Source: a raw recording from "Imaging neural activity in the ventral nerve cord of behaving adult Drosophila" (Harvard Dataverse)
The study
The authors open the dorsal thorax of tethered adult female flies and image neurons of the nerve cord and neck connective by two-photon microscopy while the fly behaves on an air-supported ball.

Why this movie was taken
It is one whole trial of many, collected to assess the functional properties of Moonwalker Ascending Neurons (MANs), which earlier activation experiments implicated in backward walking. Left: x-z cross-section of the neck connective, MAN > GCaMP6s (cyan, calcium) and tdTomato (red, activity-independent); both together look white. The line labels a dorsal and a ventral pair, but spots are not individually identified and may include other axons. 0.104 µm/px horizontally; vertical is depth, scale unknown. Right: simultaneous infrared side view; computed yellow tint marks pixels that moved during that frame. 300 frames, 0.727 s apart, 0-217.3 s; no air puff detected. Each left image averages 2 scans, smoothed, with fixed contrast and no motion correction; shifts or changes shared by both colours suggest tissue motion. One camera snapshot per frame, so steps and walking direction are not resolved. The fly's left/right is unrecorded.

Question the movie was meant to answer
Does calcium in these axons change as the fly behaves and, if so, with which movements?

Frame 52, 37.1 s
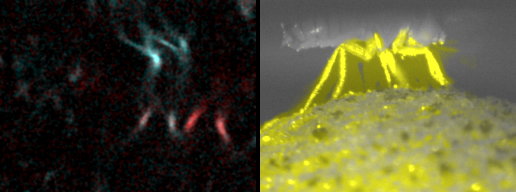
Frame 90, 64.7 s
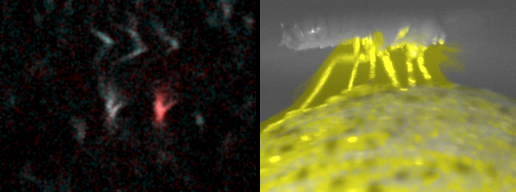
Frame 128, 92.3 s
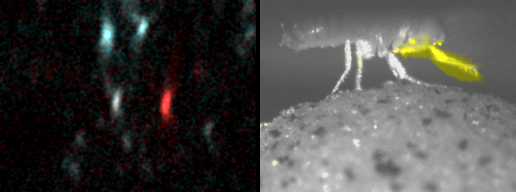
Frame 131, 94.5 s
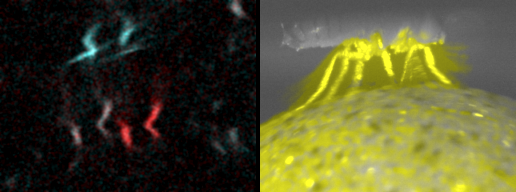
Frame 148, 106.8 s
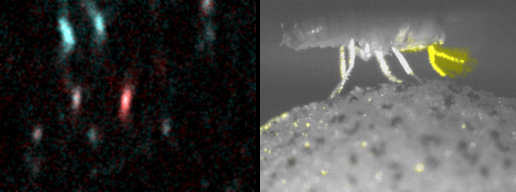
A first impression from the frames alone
Upper axons fall nearly silent during unbroken vigorous leg movement and switch back on within about a second. Seen: the upper pair's GCaMP6s falls to tdTomato level by 68.3 s and to about a third of it by 72.7 s, while tdTomato persists and the legs and ball move in every frame. It dominates again by 74.1 s. Similar falls occur at about 27-31, 154-158 and 185-188 s. A plain walking, effort or arousal signal should not switch off mid-bout. Known: other recordings from these neurons found ball pushing and backward walking encoded more prominently than forward walking. Inference: the fly may be walking steadily forward in the dips, or synaptic inhibition or adaptation may gate the axons within a bout. Walking direction is not resolved.

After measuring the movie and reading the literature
Moonwalker axons can fade while walking continues
In a walking fly, calcium in a pair of axons running from the nerve cord towards the brain can fade over several seconds and jump back within about a second while the legs never stop, so these axons do not simply report walking, but what makes them fade or return could not be tested here.

The test that would explain this observation cannot be run: single snapshots do not show push-downs or walking direction, and my substitutes came out null or mixed. What follows separates the sound observation from its untested cause.

The first reader saw the upper pair of Moonwalker Ascending Neuron axons go dark while the fly kept stepping. That is real. The GCaMP6s/tdTomato ratio slides from 2.1 at 62.5 s to 0.33 at 72.7 s with the ball moving in every frame, then reaches 1.75 at 74.2 s. Red persists, both halves agree, a red-only mask gives the same trace and the lower axons stay up. Averaging and display smear the spots but could not remove cyan alone. Three of four cited dips fall below display parity; that at 185-188 s only halves.

Low periods during movement recur in two of three other movies, so in three of four movies and two of three flies: two in the same fly's later trial, one of them already dark at the start, and six in fly3. The third fly shows none; its axons are low most of the time, moving or still.

The reader is right that these axons do not carry a plain walking, effort or arousal signal. But the fall is gradual, over seconds, and only the return is abrupt. Nor is darkness peculiar to movement: in the main movie 26 of 77 still frames are low against 34 of 223 moving ones, many during apparent front-leg grooming.

The simplest account is that the axons fire at discrete events and calcium drains away between them. The source paper reports such events: rises in the dorsal pair when all six legs push down on the ball. A later study finds pushing and backward walking more prominent than forward walking. I put this at 60%, lowered because stops accompanied only 3 of 11 dip exits, no more than chance, and ball height and ball motion gave no consistent change at mid-bout returns. The falls are also slower than the quoted indicator decay, so firing probably tapers.

Inhibition or adaptation within a bout is not excluded, but is weaker: brightness falls with elapsed movement in all four movies, beyond chance in two, and in one after correction, while fly3 recovers repeatedly inside bouts of over a minute. Steady forward walking as a graded code is also untested.

In the passages I read the source describes rises only. What is left as new is a description of the gaps between known events. Signed ball rotation, which the authors recorded, would settle the cause.

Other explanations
(a) Inhibition or adaptation within a bout (about 12%). For: slow falls; ratio falls with elapsed unbroken movement in 4 of 4 movies. Against: only 2 of 4 reach p<0.05 (0.07, 0.0035, 0.02, 0.06) and only 1629 survives correction for four tests; in fly3, bouts of 62-75 s contain repeated falls and recoveries; in the main movie the ratio ends 5 of 6 long bouts above its minimum by 0.28 or more and one near it; dark periods also occur with the ball still.
(b) Graded code for direction or speed, low in steady forward walking (about 15%). For: forward walking is weaker in PMC10076225. Untested: direction and speed are not resolved.
(c) Another unmeasured state or movement, for example posture, head or proboscis (about 11%). Untested.
(d) Tissue motion, focus, projection or display (about 2%). Each image averages two scans, smoothed, with gamma and fixed contrast; this doubles and blurs spots and makes ratio values arbitrary, but treats moving and dark frames alike and cannot make cyan alone vanish for several frames. Red persists, both halves agree and lower axons stay.
(e) Bleaching or drift: excluded by repeated recovery.

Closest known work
PMC6197219 (opened, passages): nearest; same axons and dataset, events at leg push-downs. Left over here: the description of gradual falls between events while movement continues. PMC10076225 (opened, passages): MANs encode pushing and backward walking more prominently, forward walking weakly, and forward walking often co-occurs with pushing; class averages, not time courses within movement. PMC11446846 (opened, passages): BRK ascending neurons for halting, different cells. PMC10168698 (opened, passages): walk-related brain activity, not MANs. PMC7710706 (abstract only): MDN targets.

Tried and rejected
Stops as the trigger of return: 3 of 11 dips, no excess over chance; ball pause p=0.65, 0.15. Ball motion over all returns rises rather than falls (upper-tail p about 0.02-0.03), since many returns follow standing or grooming. Ball-edge height: null and noisy. Ball sharpness: mixed; rises over all returns (p 0.000 and 0.014) but not at in-run returns (p 0.08 upward in main, 0.10 downward in 1629), and possibly tint-affected. Time in bout: consistent sign, weak; the main-movie median beyond 10 s rests on 7 frames. Claim that 170517_fly1 repeats the dip: withdrawn. First detector flagged tiny rises in 1629; a minimum level was then required. Two-frame dropout near 92 s in 1629 excluded. No positive control for push-down exists in these snapshots, so those nulls count little.

